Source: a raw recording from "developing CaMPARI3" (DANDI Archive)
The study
CaMPARI is a fluorescent calcium sensor that violet light converts permanently from green to red while calcium is high. Its fluorescence also dims reversibly on binding calcium (opposite sign to GCaMP). To develop CaMPARI3, the authors expressed CaMPARI1 and candidate variants in mice with viral vectors and compared them by two-photon imaging of living visual cortex.

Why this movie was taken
One of many recordings comparing variants. Living mouse phpV18-3 (P60) expresses variant 18 after retro-orbital injection of a PHP.N-capsid virus. Visual cortex, 100 µm deep by the recording's name, 950 nm excitation. Visual stimulation was given; type and timing are not stored. Left: fluorescence, darker when calcium rises. Right: same area, fall below each pixel's 85th percentile in this clip, in noise units (1 black, 13 white), so dimming appears white. 150 frames, 0.4 s apart, 0-59.6 s; each averages 12 raw frames (30 Hz), from raw frames 2133-3932 of 9640. Crop 172x172 of 512x512 pixels, enlarged 2-fold; scale unknown. Smoothed in time and space, more on the right. Crop and excerpt were chosen using the authors' traces, so not a random sample. Motion and bleaching are uncorrected; noise mottle, tissue movement, stray light or vessel shadows can also appear on the right.

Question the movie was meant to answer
Does the sensor's fluorescence change during visual stimulation, and if so where, when and for how long?

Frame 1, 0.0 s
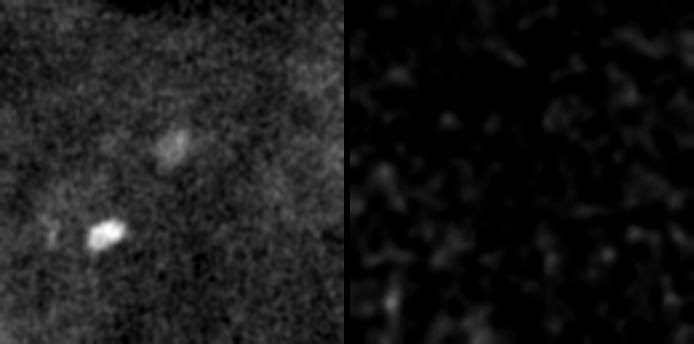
The system is living visual cortex at a depth of about 100 µm, which in mouse usually lies near the border of layer 1 and layer 2. Two bodies, probably neuronal somata, stand out here: one compact and very bright, the other fainter. Around them lies dim, continuous fluorescence, probably neuropil, the mesh of dendrites and axons that express the sensor too finely to be resolved.

When such a neuron fires, voltage-gated channels admit calcium. Calcium-loaded calmodulin in the CaMPARI variant then binds its partner peptide and dims the fluorophore, and the signal recovers as pumps and exchangers clear the calcium. Activity should therefore appear as a temporary darkening. The lasting green-to-red conversion also needs violet light, so it is not what this map follows. The recording tests whether visual stimulation causes such dimming, and in which cells.

At this moment the tissue looks close to its calcium baseline. The bright cell is strongly fluorescent, and at both cells the dimming map stays near black, with only weak mottle. The strongest faint patch, below and beside the bright cell, matches no visible soma and could be noise. The brightness gap between the two cells cannot be read as a calcium difference, since viral dose and focal depth also set it.

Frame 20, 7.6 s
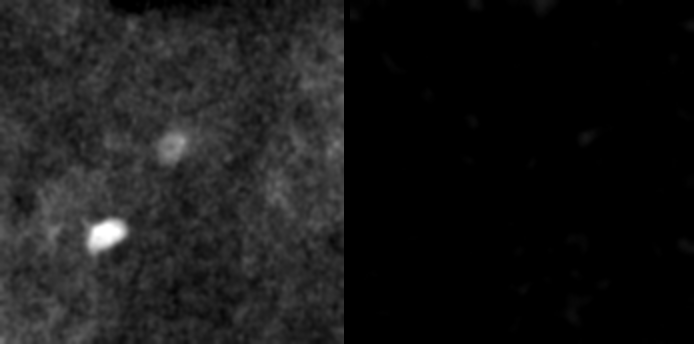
The cortex mostly stays near its calcium baseline, but the bright cell passes through one brief dip that could be a small calcium rise. Between about 3.6 and 6.0 s its soma loses roughly a tenth of its brightness, deepest at 4.4 s, and it is back by 6.4 s. The dimming covers the whole cell body and stands clearly above the mottle, so it is not an edge effect of sideways movement. The fainter cell and the neuropil darken at the same moment, which points to a shared component, such as depth movement, a change in blood above the tissue, or network activity. The bright cell loses more than that shared change explains, so a few spikes loading its sensor remain possible.

By 7.6 s the bright cell and the surrounding neuropil are near their upper brightness, and the map is almost black. The neuropil has brightened and darkened together across the field, which is not what one neuron firing alone would do.

The fainter cell shows a hint of a rim around a darker centre, but averaged over neighbouring moments it is brightest in the middle. No nucleus can be resolved in it.

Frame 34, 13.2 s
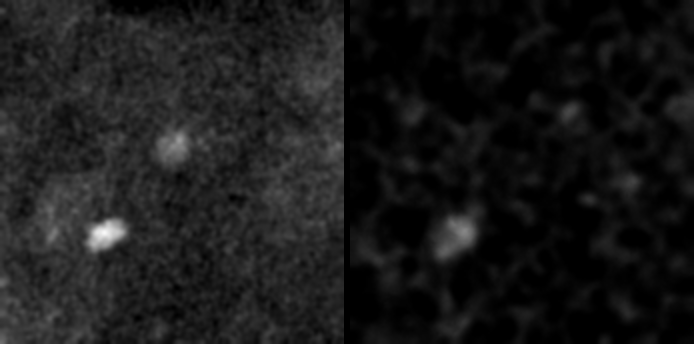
The bright cell is probably entering a calcium rise, slower and deeper than its brief dip near 4.4 s. It stays near baseline until about 10.4 s, begins to dim by 11.2 s, is clearly dimmer by 12.4 s and has lost about 13% of its brightness by 13.2 s. The dimming covers the whole cell body, as expected if repeated spikes let calcium accumulate in the cytoplasm and the sensor binds it. The build-up over about 2 s could reflect continued firing or slow sensor binding, and smoothing stretches it further.

The neuropil and the fainter cell darken over the same 2 s, and mottle spreads across the map. That could be shared input to the local network, a shift in depth, or blood dimming everything beneath it. Early on, however, the bright cell falls well ahead of the neuropil: at 12.4 s it has already dimmed strongly while the neuropil has changed little. This favours a component of its own, on top of the shared one. The fainter cell falls only about as much as the field around it. Without stimulus timing, the rise cannot be called visually evoked.

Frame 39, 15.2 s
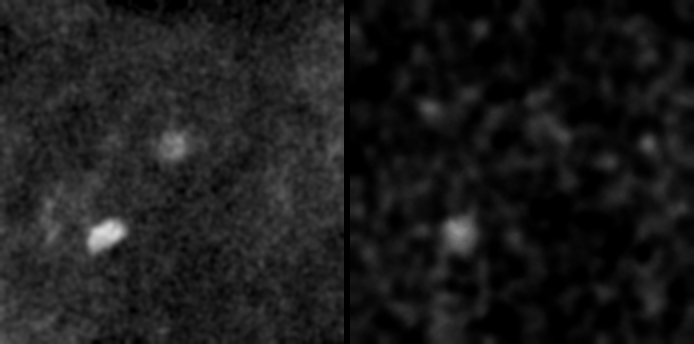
The bright cell probably still holds raised calcium, about 4 s after its dimming began, with no return to baseline. It eases slightly around 14.0-14.4 s and deepens again by 14.8-15.2 s, to about 13-15% below its earlier level, a wobble too small to count as a second burst. Continued firing could sustain calcium this long, but slow release by the sensor could outlast the spikes: the parent CaMPARI1 unbinds calcium with a time constant of about 3.4 s in vitro (PMC6202339), though variant 18's rate is unknown.

The neuropil does not separate calcium from shared dimming here. It makes the same small recovery around 14.4 s and reaches its darkest level yet at 15.2 s, so the soma's wobble simply follows the field. A shift in depth, blood or network activity could produce that shared part. Only the soma's extra loss, about a tenth beyond the field, points to this cell.

The thin process at the bright cell's tapered end also loses contrast during 12-15.6 s. Calcium in a dendrite or loss of focus would both do this. The fainter cell dims about as much as the neuropil and shows no separate response.

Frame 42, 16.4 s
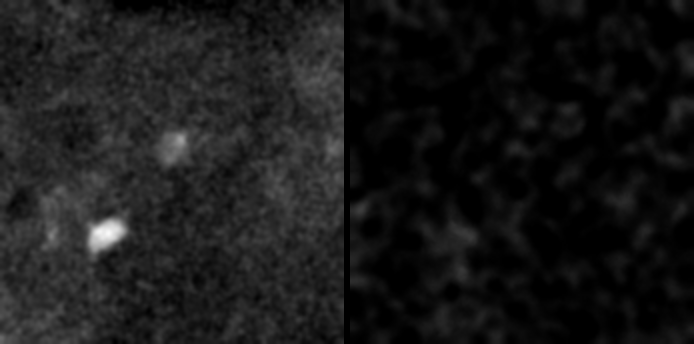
The bright cell is recovering but has not reached baseline, probably as pumps and exchangers clear calcium and the sensor releases what it had bound. Its soma brightens steadily from 15.2 s, by about the same step each 0.4 s, and by 16.4 s it has regained less than half of what it lost. The dimming map exaggerates the drop, because weak signals are compressed towards black. A smooth return fits firing that has stopped and calcium or sensor unloading that now sets the pace. Reversal in place rules out bleaching as the cause.

Recovery alone does not prove calcium, because the neuropil brightens over the same second, so part of the return is shared. The fainter cell barely changes in brightness. Its ring-like or uneven look from frame to frame is no larger than the noise, so it gives no evidence that the tissue shifted sideways. A shift in depth remains possible. A similar response that outlasts or exceeds the neuropil's change would strengthen the calcium reading.

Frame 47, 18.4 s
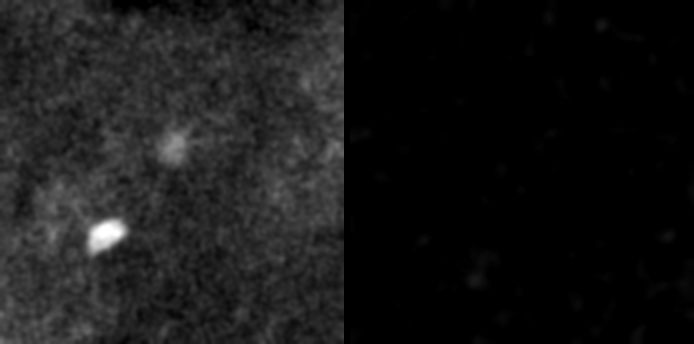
The bright cell completes its return to baseline, so the whole episode probably ended with calcium cleared and the sensor unloaded. Its soma keeps brightening through 16.8-17.6 s, with a pause near 17 s when it is still clearly dimmer than the tissue would predict, and is fully bright again by 18.0-18.4 s. Recovery therefore took about 3 s and the episode about 7 s in all, from roughly 11 s. A return this gradual fits unloading of a slow sensor: CaMPARI1, the parent of this variant, releases calcium with a time constant of about 3.4 s in vitro (PMC6202339). The spikes may have ended well before the signal did.

The neuropil and the fainter cell brighten over the same 2 s, leaving nearly the whole field close to its upper brightness. This shared part could be fading network activity, a change in blood above the tissue, or a return of focus. The fainter cell recovers no more than the field does, so it shows no calcium signal of its own.

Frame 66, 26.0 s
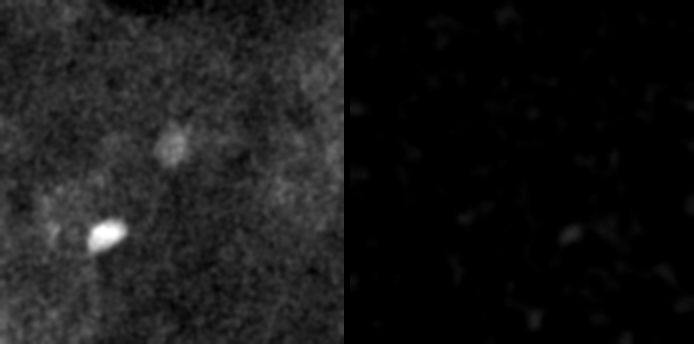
The bright cell stays near its calcium baseline apart from one short dip, so the earlier long episode does not recur in the 8 s after its recovery. Around 20.8 s its soma dims by about 8%, but the neuropil and the fainter cell darken with it, and all have recovered by 22.4 s. A change shared this widely is more likely a shift in depth, a change in blood or a weak network signal than spiking in one neuron. At a similar neuropil level during the 12-16 s episode the soma was dimmer than it is now. This modestly supports a cell-specific calcium component in that earlier response.

The fainter cell shows no separate dimming. The small patch at 26.0 s lies on no visible soma and is probably noise.

The thin process leading away from the bright cell's tapered end is clear again from about 19 s, as it was before 11 s, after fading while the soma was dim. It is probably a dendrite or axon filled with sensor, which strengthens the cell's reading as a neuron. Its fading and return with the soma would fit shared calcium, but so would a small change of focus.

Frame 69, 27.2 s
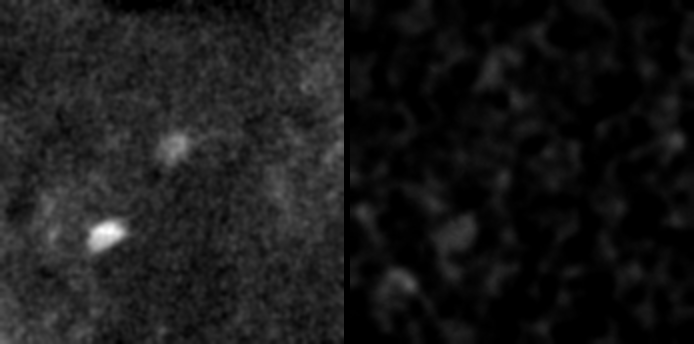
The bright cell may be starting another calcium rise, but shared dimming makes this less secure than the 12-16 s episode. Its soma is still near baseline at 26.4 s, dims by 26.8 s and by 27.2 s has lost about a tenth of its brightness. The dimming fills most of the soma outline, as expected if spikes admit calcium and the sensor binds it throughout the cytoplasm.

The neuropil darkens over the same 0.8 s, and mottle spreads across the map. An arc-shaped patch beside the cell, on no visible soma, is at least as strong as the soma signal. It could be active neuropil, but a shift in depth or a change in blood would also dim the field. The fainter cell dims only slightly, about as much as the field, so it adds no separate response.

A faint extension of dimming below the soma lies near the thin process, but cannot be told from mottle, and the process itself keeps most of its contrast. Deepening at the soma while the neuropil recovers would favour calcium.

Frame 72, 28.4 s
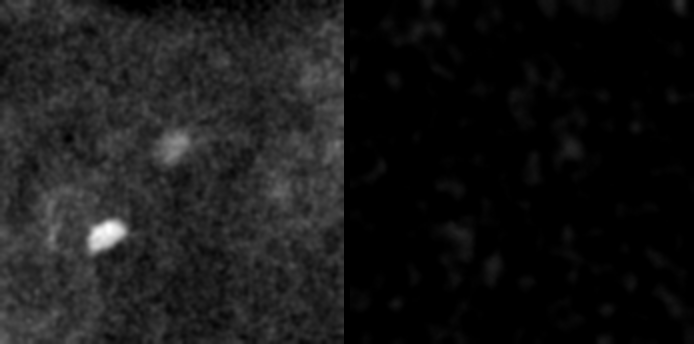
The bright cell returns towards its calcium baseline without developing a convincing second rise. Its soma dimming holds at about the same strength through 27.6 s, weakens by 28.0 s and is only a trace at 28.4 s, while the neuropil mottle and the arc-shaped patch fade over the same second. The deepening at the soma that would have favoured calcium did not occur. A brief change shared with the field, in depth, blood or network activity, is therefore the likelier cause, although a few spikes, with calcium quickly cleared, could still contribute. The dip lasted about 2 s and was weaker than the 12-16 s episode, which remains the better calcium candidate. The soma still sits about 6% below its brightest level, so its recovery is nearly but not fully complete.

Beside the bright cell, a faint ring with one brighter edge becomes clearer by 28.0-28.4 s. It could be a third, weakly expressing soma around an unlabelled nucleus, or looping processes. Its emergence fits a small change of focus or simply the brighter field, and not a calcium response.

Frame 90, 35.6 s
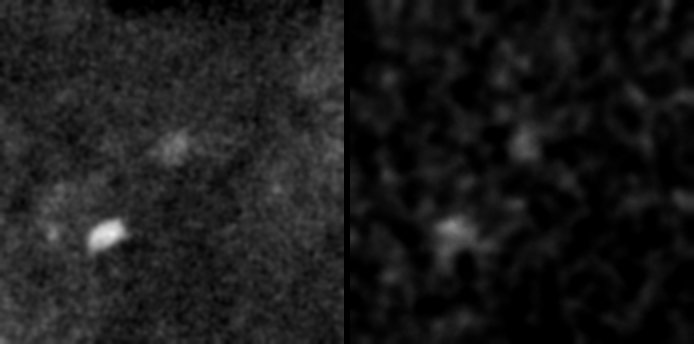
Both cells dim within the same second, and the fainter one goes first. Its fluorescence starts to fall at 34.8 s, when the bright cell is still at baseline, drops faster by 35.2 s and at 35.6 s is about 7% below its level at 34.4 s, in a patch that matches its soma. The bright cell begins to dim at 35.2 s and has lost about 11% by 35.6 s, almost evenly along its body. If this is calcium, the two neurons are joining one period of excitation, perhaps visual input, with slightly different onsets.

The fainter cell had also dipped by about 4% around 29.6 s, close to the mottle and shared with the neuropil, while the bright cell barely changed. By 34.4 s the map is almost black.

The neuropil darkens too as both cells dim. Active neuropil would do that, but so would a shift in depth or a drop in light reaching the tissue. The two cells' different onsets argue against a purely uniform loss of light. Somata staying dim after the neuropil recovers would favour calcium; matched recovery would not.

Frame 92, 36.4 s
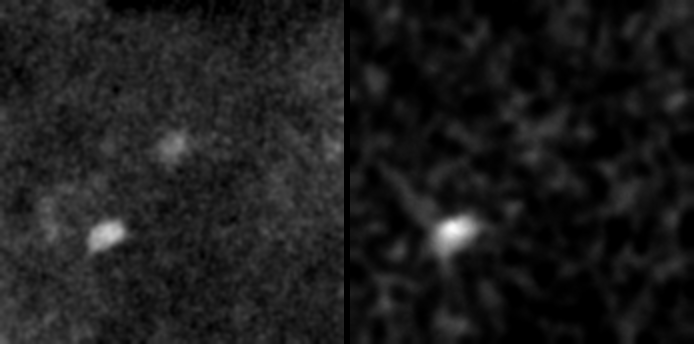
The bright cell is now in its strongest calcium rise so far and pulls away from the fainter cell. Its soma darkens steeply within 0.8 s, to nearly a fifth below its level at 34.8 s, and the dimming map approaches the top of its scale over most of the cell body. Repeated spikes probably admit calcium faster than pumps remove it, so more sensor is bound.

The fainter cell has stopped dimming: it regains a little by 36.0-36.4 s and merges with the rising mottle. Its dip beyond the field therefore lasted only about a second, which could be a brief response of its own or a passing change of focus. The neuropil darkens slightly further while the soma deepens, but several times too little to explain the soma's fall, judged by how the two moved together in earlier shared dips. A field-wide focal shift or loss of light is therefore not enough.

A faint straight band of dimming also extends from the soma, clearest at 36.4 s, and another lies below it along the thin process. These may be dendrites, where backpropagating spikes are known to open calcium channels, but they are close to noise, and slight defocus of a process could mimic them.

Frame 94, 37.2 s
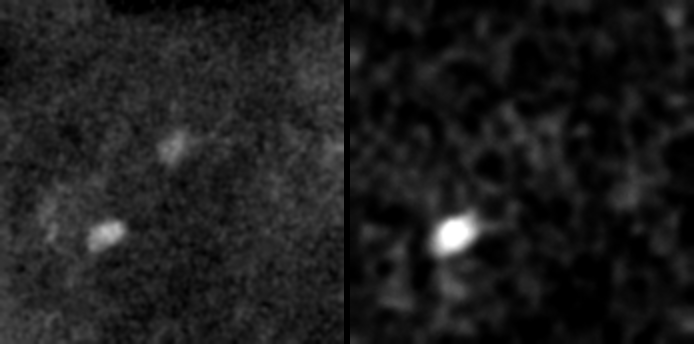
The bright cell's calcium is probably still climbing, with entry through voltage-gated channels outpacing extrusion as the neuron keeps firing. Its dimming reaches the top of the map's scale at 36.8 s and fills most of the soma by 37.2 s, where the map can no longer show a further rise. Its fluorescence still falls, to about a quarter below its level at 34.8 s, and does so nearly evenly along the cell. This fits sensor binding calcium throughout the cytoplasm, and is hard to explain by sideways movement, which should dim one edge.

The neuropil also reaches its darkest level so far, so part of the fall is shared, perhaps through depth, blood or network activity. Going by earlier shared dips, this accounts for less than half of the soma's loss. The fainter cell is slightly brighter than at 35.6 s and shows no matching deepening. This remains the best calcium candidate so far.

The straight band suggested earlier as a dendrite fades into mottle by 37.2 s. The thin process below the soma, however, almost loses its contrast with the surrounding tissue as the soma darkens. Calcium entering that process would do this, but so would a small loss of focus.

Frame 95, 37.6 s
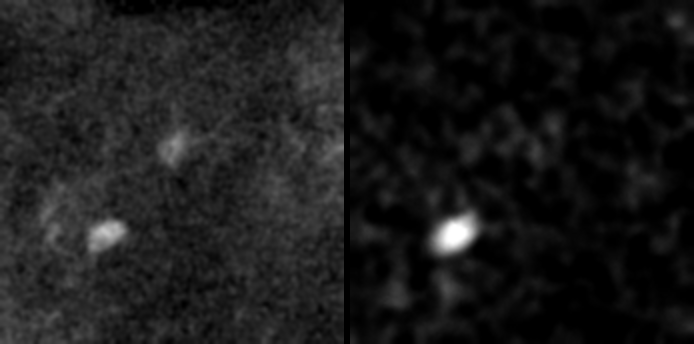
The bright cell's calcium has probably reached a plateau or is just past its peak, with entry and extrusion now close to balance. Its soma is still dimmed to the top of the map's scale, but that saturated core is slightly smaller than 0.4 s earlier, mainly at one end, and the cell has regained a little of its own brightness. This gives no support to the continued climb suggested at 37.2 s, though so small a change does not yet establish recovery.

The neuropil brightens while the soma stays dim, and the soma gains less than that shared brightening would predict. This meets the test set at 35.6 s for the bright cell, favouring calcium bound within this neuron over lost light or a field-wide focal shift. The fainter cell also brightens slightly with the neuropil, so strong firing appears confined to one of the two cells.

The straight band is now almost gone, which makes it a weak candidate for a dendrite. The thin process below the soma is still hard to see although the neuropil has recovered. That fits calcium in the process somewhat better than a field-wide loss of light, but a local loss of focus would look the same.

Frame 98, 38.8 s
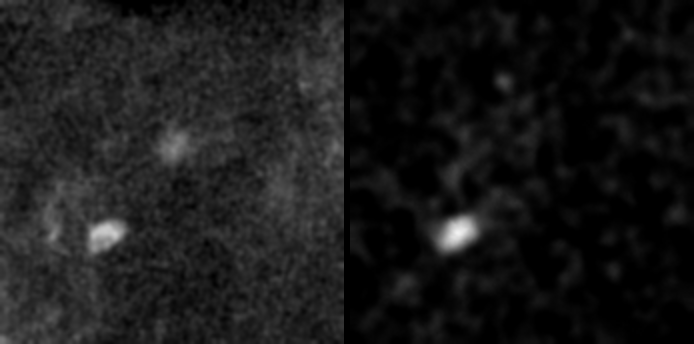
The bright cell has passed its peak but keeps much of its calcium load, about 4 s after this dimming began. The soma drops below the top of the map's scale by 38.0 s and then barely changes through 38.8 s, still almost a fifth below its level before the rise. This early decline supports the "just past its peak" reading at 37.6 s.

A step followed by a hold fits firing that slackens without stopping, so that residual entry again balances extrusion. Slow release of calcium by the sensor could also prolong the signal, though alone it should give a continuing decline. Part of the step may not be calcium at all, because the neuropil also brightens by 38.0 s and then darkens slightly, which could flatten a recovery already under way at the soma.

The soma stays strongly dimmed against this quieter neuropil, which again favours activity in this cell. The fainter cell shows no matching dimming and keeps its place and brightness. The thin process regains most of its contrast by about 38-39 s, while the soma is still dim. A thin branch can clear calcium faster than a soma, but a small change of focus could also restore it.

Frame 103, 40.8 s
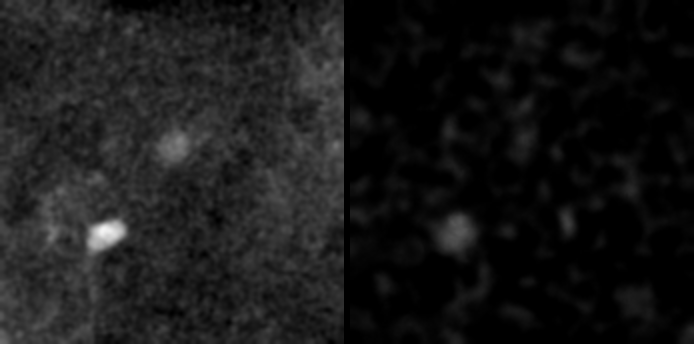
The bright cell is now clearing its calcium load, with extrusion outpacing entry as firing probably wanes or stops. Its soma stays almost a fifth dimmer until about 39.2 s, then brightens steadily in the same place and by 40.8 s has regained about half of that loss. It has not reached baseline, nearly 6 s after this rise began. Reversal excludes bleaching. The neuropil brightens only a little over the same time, too little to account for the soma's return, which favours sensor unloading within this cell over a field-wide return of focus or light.

The pace resembles the recovery that began near 15 s, which also took about 3 s. A decline with a time constant of roughly 3 s is close to the rate at which CaMPARI1 releases calcium in vitro, about 3.4 s (PMC6202339). Sensor unbinding may therefore set the pace, hiding how quickly firing and calcium themselves ended, although variant 18's own rate is unknown.

The fainter cell shows only a weak patch, no clear response of its own. The bright cell's thin process is clear again by 40.8 s, as before the rise.

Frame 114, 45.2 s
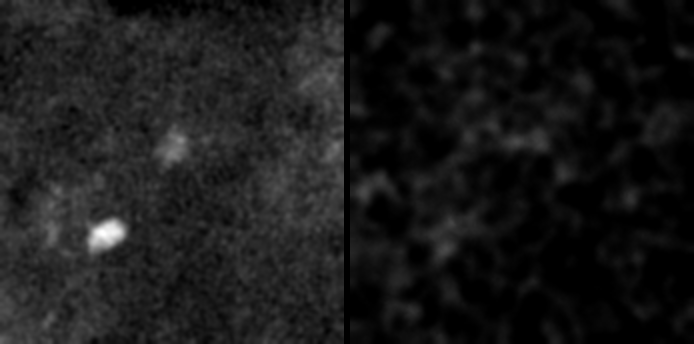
The bright cell finishes clearing its calcium load and returns to baseline, so its strongest response ends fully reversed. Its dimming is weak by 41.6 s and close to the mottle by 42.4 s, and the soma goes on brightening until about 43.6-44.0 s, back to its level before the rise. The whole episode therefore lasted about 7-8 s, with a fast rise, a short hold and a slower decline. Baseline persists through 44.4 s, consistent with firing that stopped and sensor that unloaded as calcium was extruded.

The fainter cell carries a weak patch over part of its soma from about 42.4 s, clearest at 43.2 s, but its brightness changes by only about 1%. The patch mainly records that this cell has settled about 3% below its level at 34 s. Slow bleaching, drift in depth or a small sustained calcium load could each explain that; no separate event is visible.

By 45.2 s dimming spreads through the neuropil and over the bright cell, strongest at its tapered end, and its thin process has faded. This favours a shared change in depth, blood or activity over a new response, though a weak network signal remains possible.

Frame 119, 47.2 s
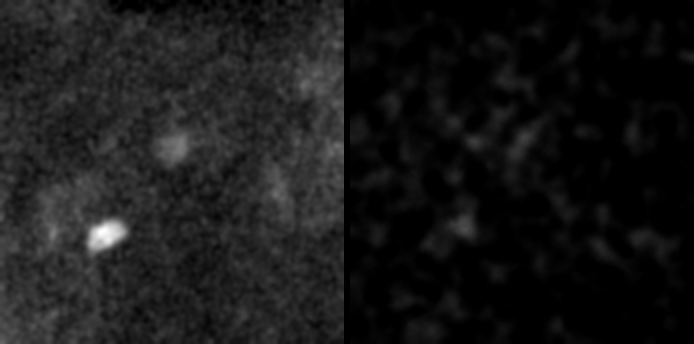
The bright cell dims again by about a tenth, but a change shared with the neuropil is the likelier explanation than a new burst. The dip is deepest at 45.6 s, covers the whole soma, and stays almost as deep through 46.8 s. By 47.2 s it is fading from the tapered end first and lingers at the rounded end. The neuropil darkens over the same interval. The soma falls only somewhat more than the field, much as in its short dips near 4.4, 20.8 and 27.2 s and far less than at 36-37 s. A few spikes could contribute, but calcium should not stay confined to one end of a soma for long, so a small tilt or depth shift probably shapes the late patch.

The fainter cell keeps its weak patch, but its brightness is flat, so it neither shares the bright cell's dip nor shows one of its own. This argues against a large common displacement and against simultaneous firing. A faint elongated structure emerges well away from both cells from about 46.0 s, probably as focus shifts, which agrees with a change in depth.

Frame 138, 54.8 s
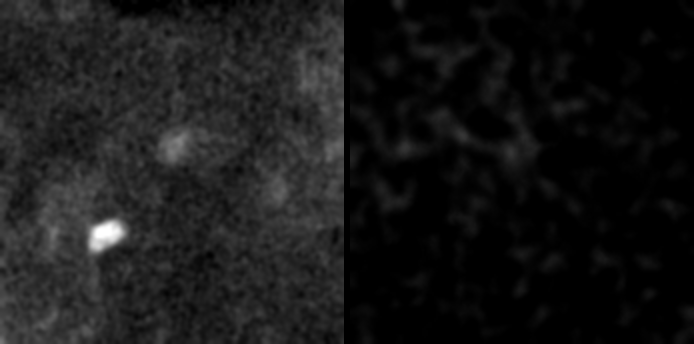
The fainter cell stays dim while everything around it brightens, its best but still weak sign of a calcium rise of its own. A patch matching its soma is compact at 48.4 s, blurs into a streak within wider mottle at 49.6 s, and is compact again at 50.8-51.6 s, when the neuropil and bright cell have recovered. The cell then dims further from 52.4 s, is darkest at 53.2-53.6 s and recovers by 54.8 s. This last dip is only about 2-3% and lasts about 2 s; the neuropil darkens with it, while the bright cell barely changes. Sparse firing could keep some sensor calcium-bound for these few seconds, then let it unload.

The signal is far below the bright cell's 36-38 s response. The cell has also been losing brightness slowly since the start of the clip, by about 8-9%, and since 35 s it has not returned to its earlier level. Bleaching or drift in depth therefore supplies part of the patch, and a local focal change cannot be excluded.

The bright cell dips at 49.6 s together with the neuropil and is back by 51.2 s, probably a shared fluctuation.

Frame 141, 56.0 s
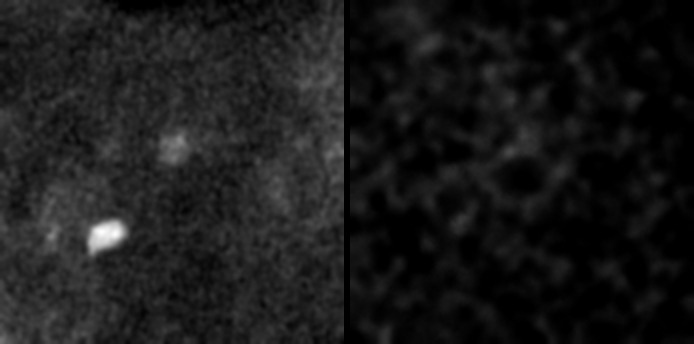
The fainter cell may still hold a trace of raised calcium, but the signal stays too weak to separate from noise or movement. The dimming that had nearly gone at 54.8 s firms up slightly over its soma by 55.2-55.6 s, then blurs into mottle by 56.0 s. A few more spikes could briefly rebind some sensor. However, the patch is split into two lobes and never fills the cell as the bright cell's response did at 36-38 s, so this adds little to the case for the fainter cell.

The bright cell remains near baseline, with at most a faint trace along one edge at 56.0 s.

Weak dimming spreads through the neuropil over the same second. Meanwhile, the bright cell's thin process and a diffuse structure far from both cells fade, and the spot beside the bright cell sharpens. Structures changing in opposite directions suggest a small focal shift more than a network-wide calcium rise.

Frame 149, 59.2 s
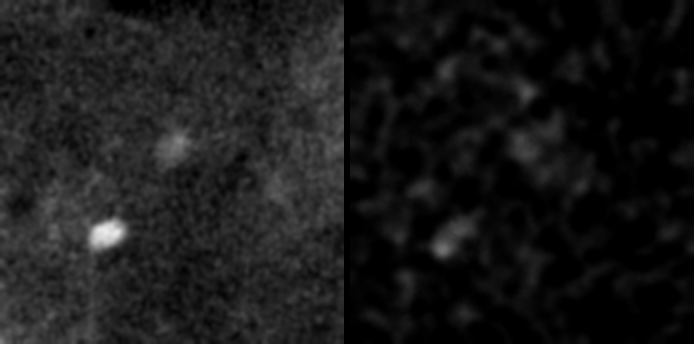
Both cells may be starting a weak calcium rise together, but slight tissue movement explains it at least as well. The bright cell stays near baseline through 57.6 s. Dimming then appears across its soma by 58.0 s and strengthens through 59.2 s, while a patch matching the fainter cell emerges by 58.8 s. Shared excitation could load the sensor in both neurons.

However, the bright cell's dimming is strongest at its tapered end, which looks blunter by 59.2 s, whereas the 36-38 s response centred on the soma. Calcium should spread through the cytoplasm within this second, so a tip moving out of focus is likelier. A thin curved line beside this cell, clear around 57.6 s, also fades, and similar patches lie where no soma is visible.

The clip ends too soon to test recovery. The bright cell's 36-42 s episode therefore remains the only strong calcium candidate, and its link to visual stimulation stays unknown.

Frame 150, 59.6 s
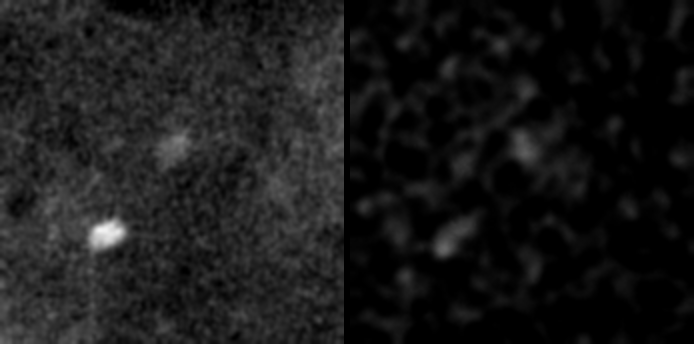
Neither cell develops a convincing calcium rise in the clip's last 0.4 s. The bright cell's weak dimming has stopped strengthening: its brightness is practically unchanged, and the loss is still strongest at its tapered end, about 14% there against 7-10% elsewhere. Calcium should have evened out along the soma within this time, so movement of that end out of focus remains the likelier explanation.

The fainter cell's patch becomes slightly more compact and stronger, as the cell dims by a further 1% while the bright cell holds and the neuropil brightens. These different trends weaken the idea of one shared rise or a uniform loss of light. Separate weak firing is possible, but the change is very small and this cell has been dimmer for some time. A local focal shift could also reshape the patch.

Both dimmings are unresolved when the clip ends, so recovery cannot be tested. They add little beside the bright cell's 36-42 s episode, which was far stronger, filled its soma almost evenly and fully reversed.

